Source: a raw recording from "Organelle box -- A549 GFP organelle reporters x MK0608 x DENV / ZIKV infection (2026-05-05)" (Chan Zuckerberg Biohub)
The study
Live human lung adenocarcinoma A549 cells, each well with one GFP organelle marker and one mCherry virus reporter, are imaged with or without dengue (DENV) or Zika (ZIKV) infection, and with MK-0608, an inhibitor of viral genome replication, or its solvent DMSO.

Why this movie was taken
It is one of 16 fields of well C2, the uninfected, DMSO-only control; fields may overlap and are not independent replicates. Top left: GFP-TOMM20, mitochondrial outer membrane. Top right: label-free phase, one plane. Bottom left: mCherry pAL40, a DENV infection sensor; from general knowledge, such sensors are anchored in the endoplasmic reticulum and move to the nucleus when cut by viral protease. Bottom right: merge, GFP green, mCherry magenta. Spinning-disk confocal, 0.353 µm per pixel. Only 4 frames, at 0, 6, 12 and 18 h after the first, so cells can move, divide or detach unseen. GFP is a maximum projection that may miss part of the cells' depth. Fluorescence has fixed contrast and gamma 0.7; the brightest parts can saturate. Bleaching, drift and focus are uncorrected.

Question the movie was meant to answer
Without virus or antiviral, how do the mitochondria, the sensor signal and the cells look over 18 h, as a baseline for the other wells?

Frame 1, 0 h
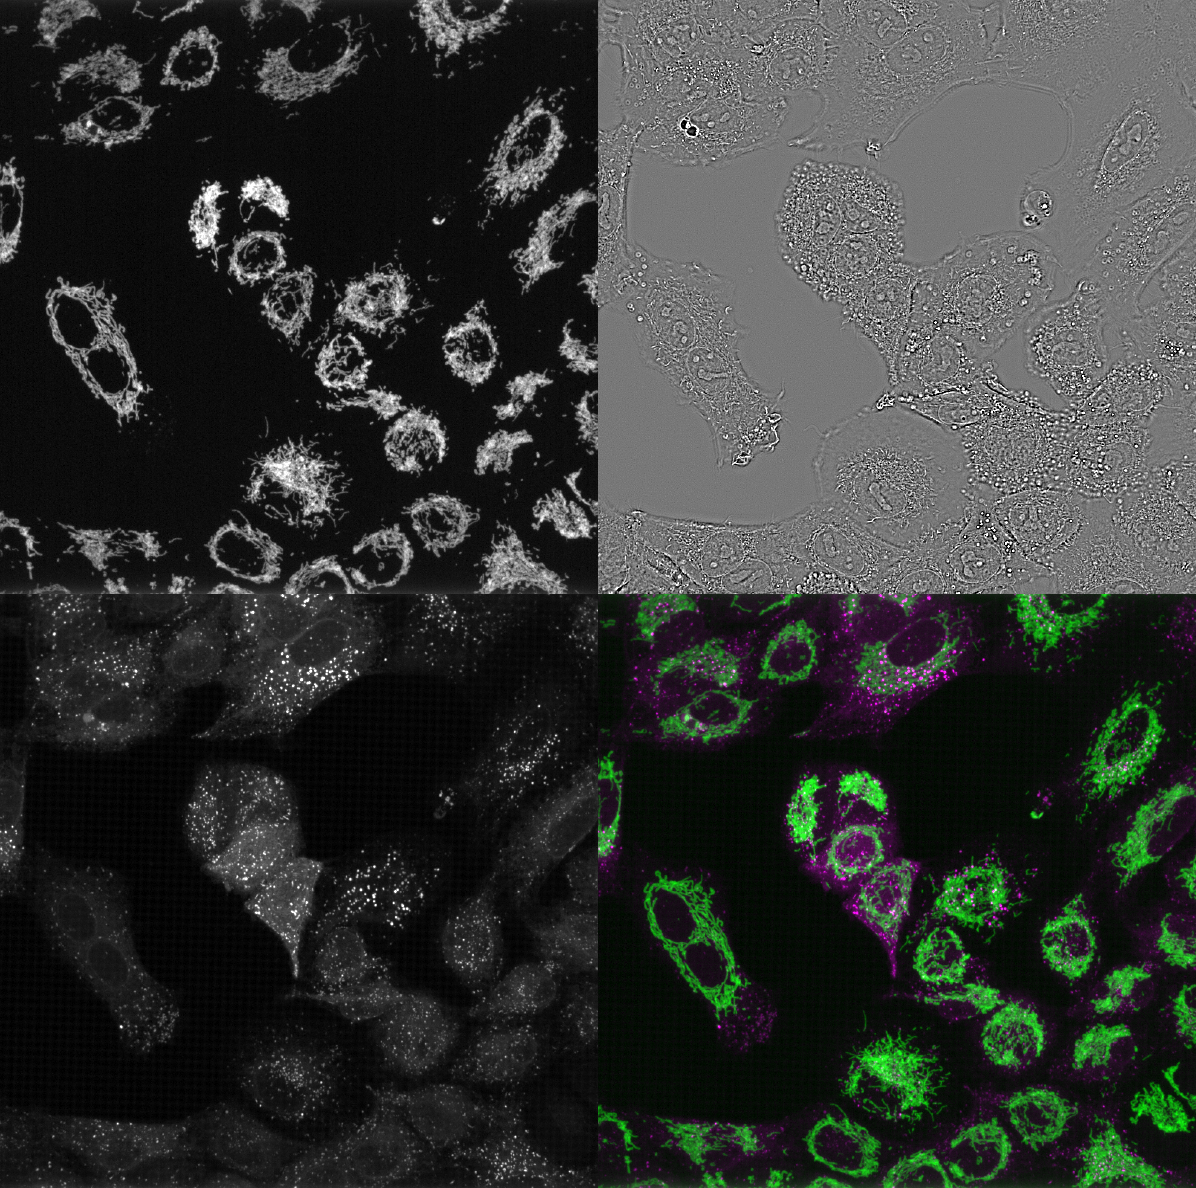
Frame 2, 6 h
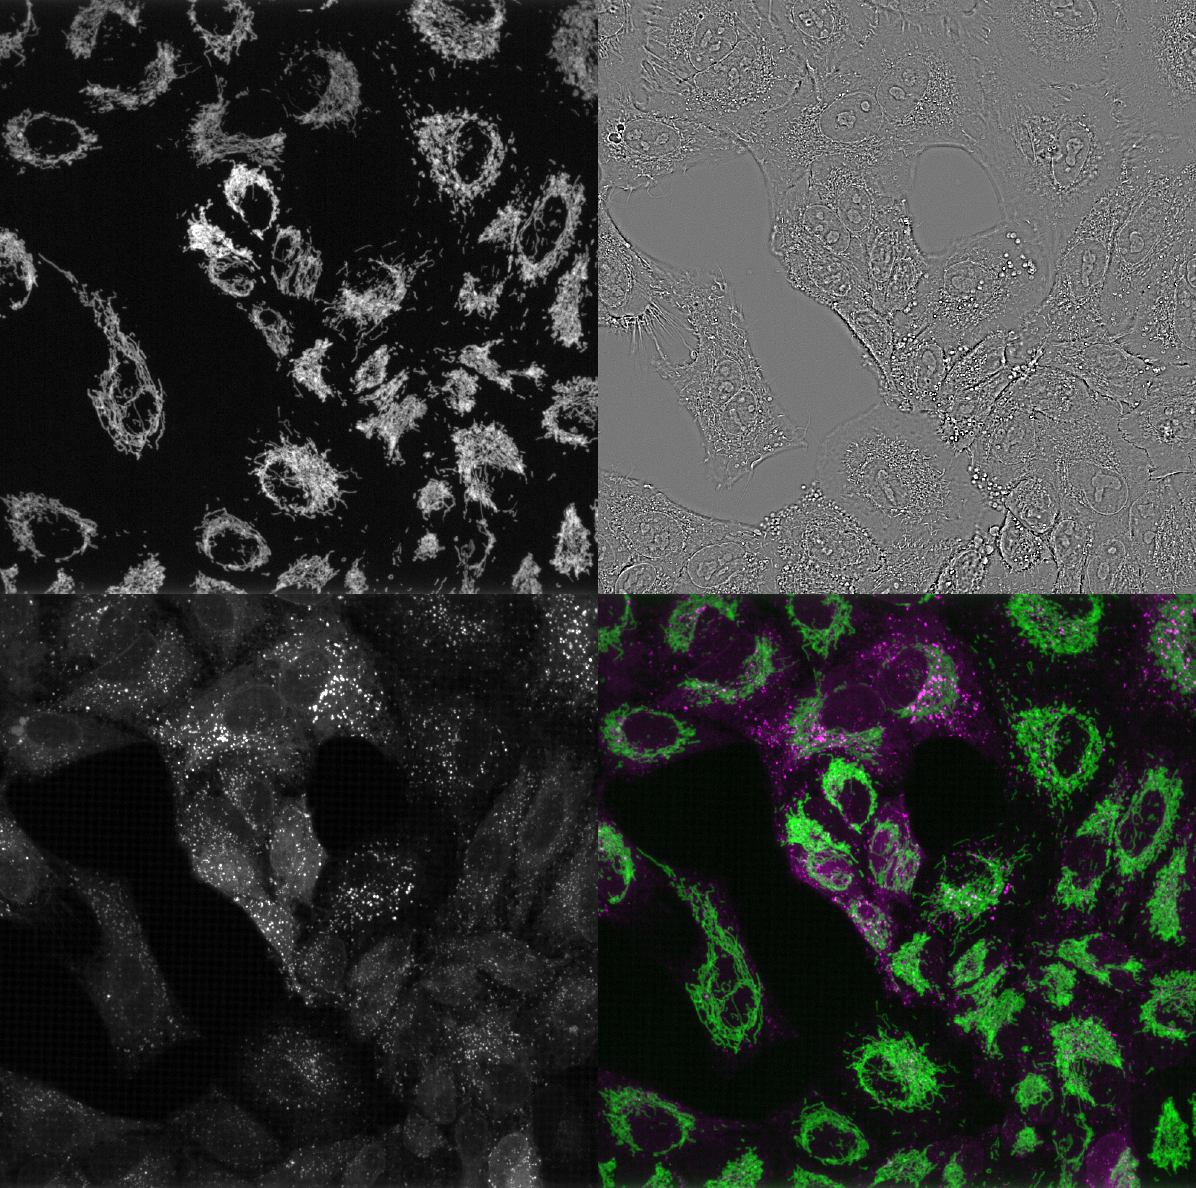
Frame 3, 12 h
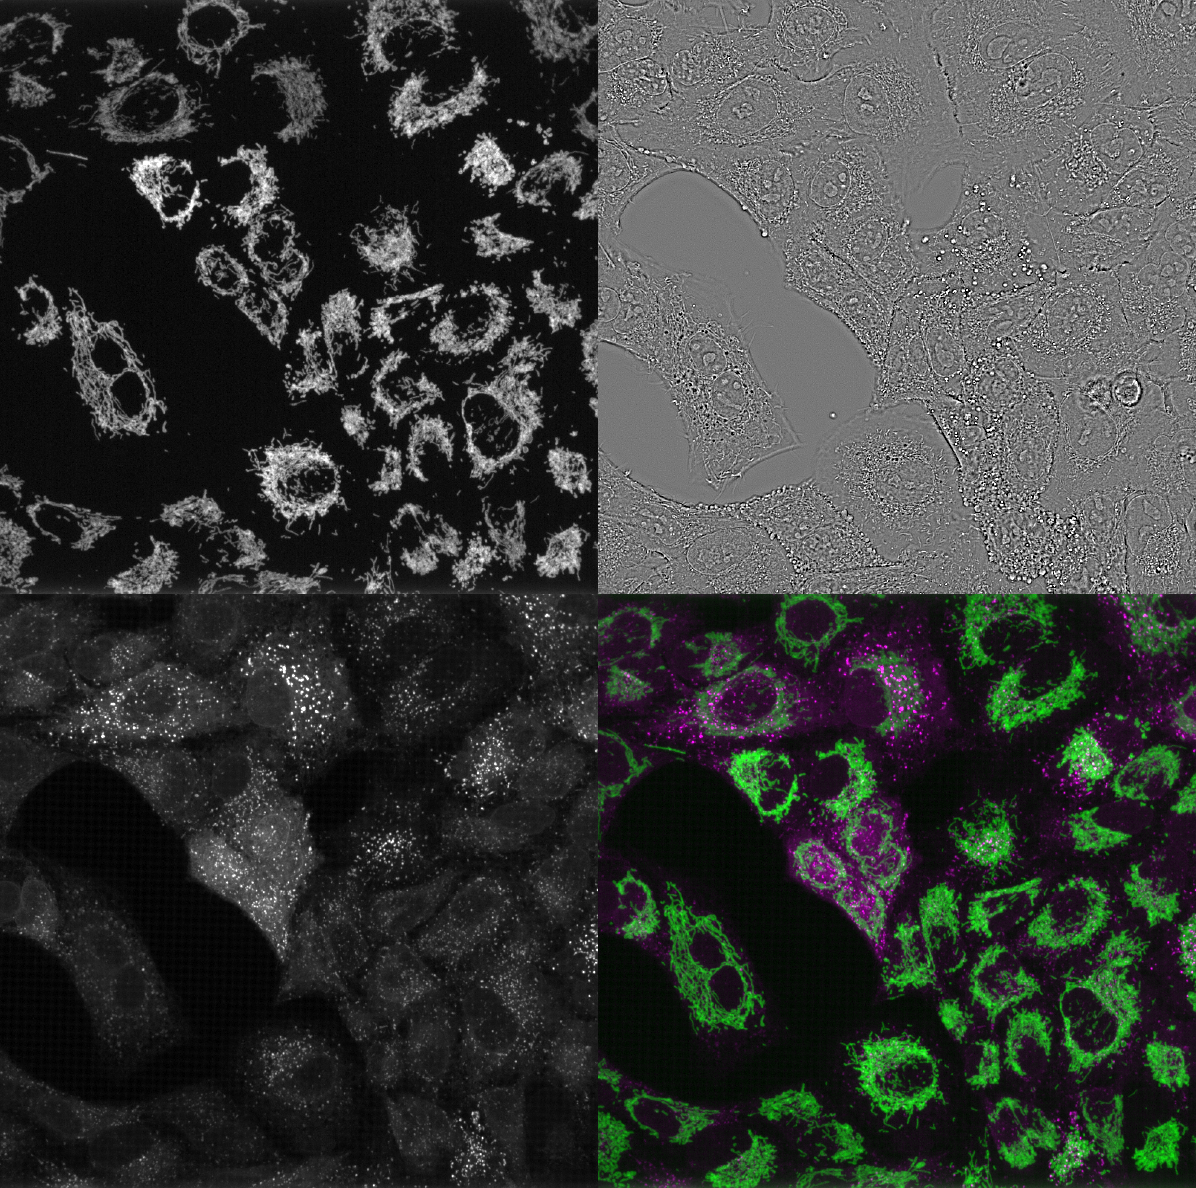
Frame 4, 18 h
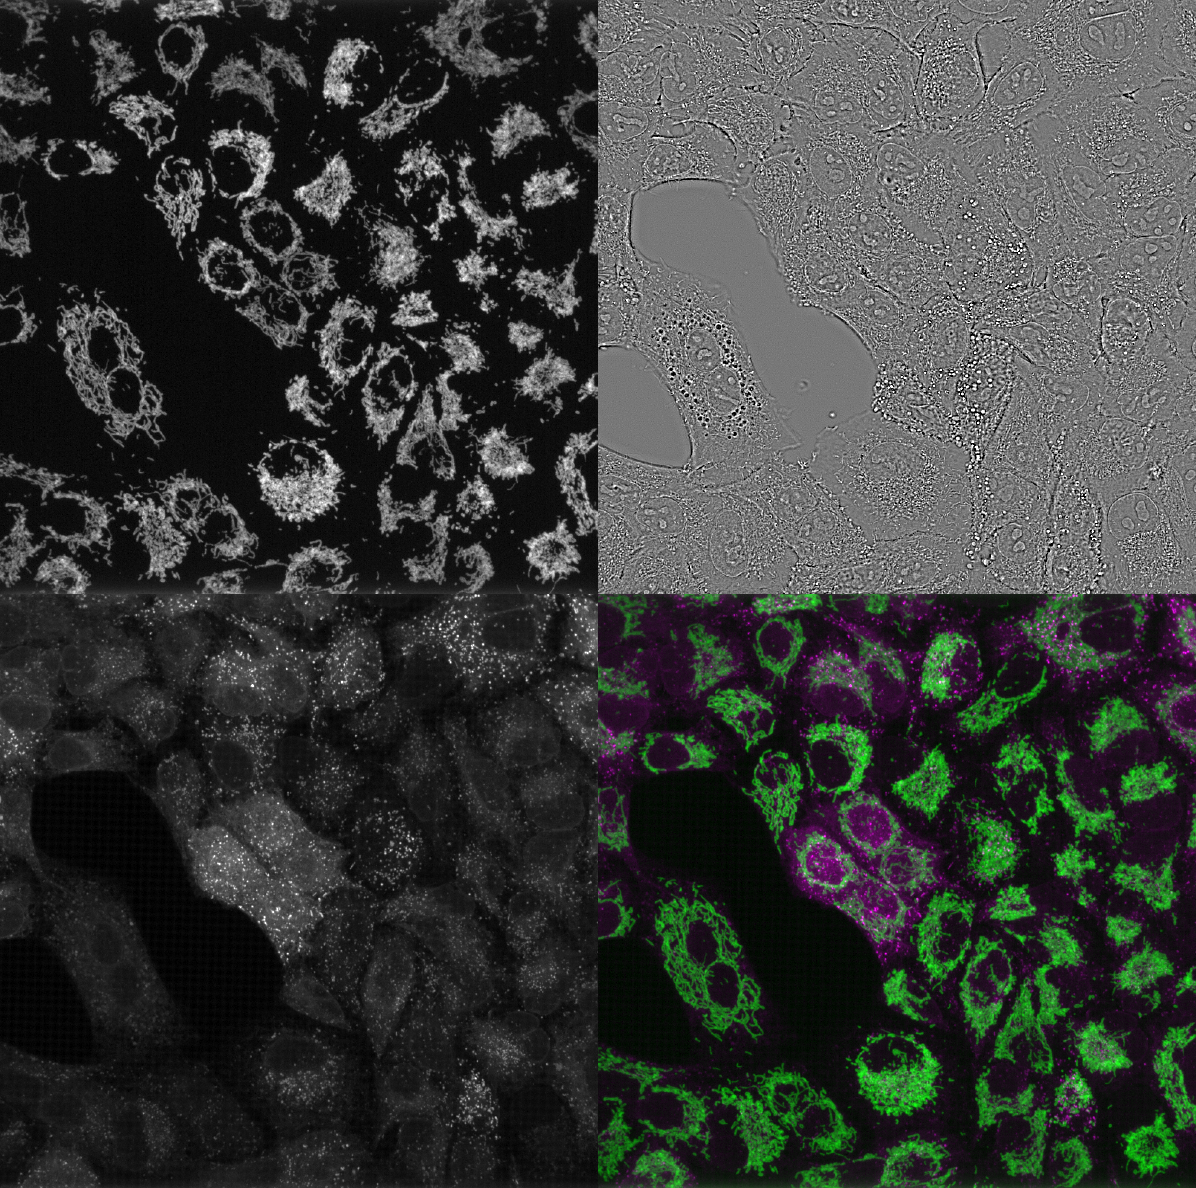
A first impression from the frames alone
The brightest sensor cells lose nuclear exclusion without virus. The brightest haze stays in one touching group, two cells at 0 h and four from 6 h. Their nuclei measure 0.8 to 1.5 times their surroundings, highest at 6 and 12 h, while most other measured nuclei are 0.6 to 0.9. Excess sensor may outrun ER anchoring, host proteases may clip it, or mCherry freed by turnover may enter the nucleus. A division before 6 h could also have trapped free reporter in re-forming nuclei, which would fit a high ratio that later falls, but this is a guess. The effect limits any infection call based on nuclear signal.

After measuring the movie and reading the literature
One bright sensor group lacks dark nuclei
In one uninfected field, a touching group of the brightest sensor cells (two, then four nuclei) shows about as much or more signal over the nucleus as around it, but brightness does not predict this in other cells, and overlying cytoplasm may explain much of it.

The deciding tests (optical sections, a nuclear marker, a blot for cut sensor) cannot be run on these files, and no infected movie was available. So the cause stays open.

Dengue sensors of this type should stay on the endoplasmic reticulum until viral protease frees them, leaving uninfected nuclei dark. In this field one touching group differs: two bright nuclei at 0 h, four from 6 h. With gamma undone, background removed and bright dots suppressed, signal over these nuclei is 0.93-1.59 times the brighter surrounding cytoplasm, median 1.23, and 14 of 14 nucleus-frames reach 0.9. Among 115 others from five movies the median is 0.71 and 24 reach 0.9. The result holds under four filter settings. Simple rings give up to 2.05, partly from the dark gap. The observation is confirmed, for one probable lineage.

A general rule that bright expression defeats anchoring is not supported. Outside the island the ratio is unrelated to sensor level (rho -0.17; 0.04 to 0.17 with an unbiased level). Of the four others as bright as the dimmest island nucleus, one reaches 0.9. With so few, a threshold remains possible.

What tracks the ratio is mitochondria and sensor dots lying over the nucleus (rho 0.52 and 0.67), and island nuclei have more of both. I infer that cytoplasm over or under the nucleus in compact cells is the main cause, about 48%. Whether the sensor panel is a projection is not stated; if it is, projection could produce much of this.

Several measurements go against that reading. The island sits about 29% above what overlap predicts. Patches free of mitochondria and dots still give 0.91-1.39 in six island nucleus-frames. In 13 of 14, signal is higher just inside the nuclear edge than outside. Nuclear area does not predict the ratio in others. Three of three mitotic chromosome plates fall to 0.26-0.35 of cytoplasm, so exclusion can be resolved, though these cells lack an envelope. A real nuclear pool is about 42% likely overall.

Division before 6 h is likely from nuclear size, but one nucleus was already 1.20 before it and two remain about 1.4 at 18 h, so trapping at division is a weak explanation.

One of four other fields, C_2_3, has four fairly bright filled nuclei. Published relatives report no translocation without protease, and the nearest, PMC11203561, notes nuclear background reduced by confocal sectioning. The lesson is ordinary: nuclear infection calls need sections and expression-matched uninfected controls.

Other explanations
1. A real partial nuclear pool in this group (poor anchoring, clipping, freed mCherry or an altered reporter copy), about 42%. For: mitochondria-free patches, residual and edge contrast; the haze is the brightest and TOMM20 looks dimmer than in adjacent cells (by eye). Mitotic chromosome plates fall to 0.26-0.35 of cytoplasm in 3 of 3, so exclusion can be resolved, but few mitochondria overlie them and there is no nuclear envelope. Against: half-ring ratios do not exceed about 1.6 at the main setting; nucleoli show no consistent dip (0.78-1.23), a test that also failed in clear nuclei. The causes inside this rival are all untested.

2. More sensor generally means less exclusion. Against: in the others rho is -0.17 with the higher of nuclear and cytoplasmic level and 0.04 to 0.17 (p 0.06-0.65) with their geometric mean, which avoids having the denominator as predictor. Of the few others as bright as the dimmest island nucleus, 1 of 4 reaches 0.9. In favour: that one is 1.68, C_2_3 alone has rho 0.34 (p 0.17), and 14 of 14 island values are high. A threshold at the island's diffuse level is not excluded.

3. Reporter trapped when nuclei re-form after division, about 5%. For: two nuclei (146-164 um2) become four (75-129 um2) by 6 h and the mean ratio peaks then; division is inferred. Against: one nucleus was 1.20 before it, and two are about 1.4 at 18 h. Small compact daughters confound it.

4. Measurement artefact only, about 5%. Ring placement inflates values, but the effect survives sector choice and four filters.

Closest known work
Nearest: PMC11203561 (opened, passages read), an ER-anchored SARS-CoV-2 PLpro sensor. Same: anchored fluorescent protein that moves to the nucleus; says confocal lowers background nuclear fluorescence in resting cells by suppressing out-of-focus light, and reports no cleavage or translocation without protease in HeLa or Huh7.5. Differs: other virus and protease; ratiometric, so independent of expression. Left as new: only one bright uninfected group in A549 whose nuclei are not dark, cause unknown.

PMC9640912 (opened, passages read): FlavER DENV sensor in live U2OS. Same design and time-lapse; mock cells (n=12) reported without translocation.

PMC12336820 (opened, passages read): same family; inactive protease leaves the signal at the ER.

PMC11614287 (opened, passages read): ER-tethered reporter perinuclear without active protease, mosquito cells.

PMC5697845 (opened, passages read): DENV sensor driving Cre; uninfected cells show punctate background EGFP, a different readout.

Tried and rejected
Whole-ring ratios: inflated by gap and neighbours. Nucleolar contrast: few pixels, no dip even in clear nuclei, uninformative. Haze against mitochondria within a nucleus: rho -0.67 to 0.60, no verdict. Mitotic plates as overlap control: exclusion is resolvable, not decisive for interphase. Recently divided-looking dim cells in C_2_9: discs with a sharp step against thin cytoplasm, cannot separate division from shape. My first reading that most island profiles lack an edge step was too strong: 13 of 14 are higher just inside than outside. Saturation and bleaching: not the cause.

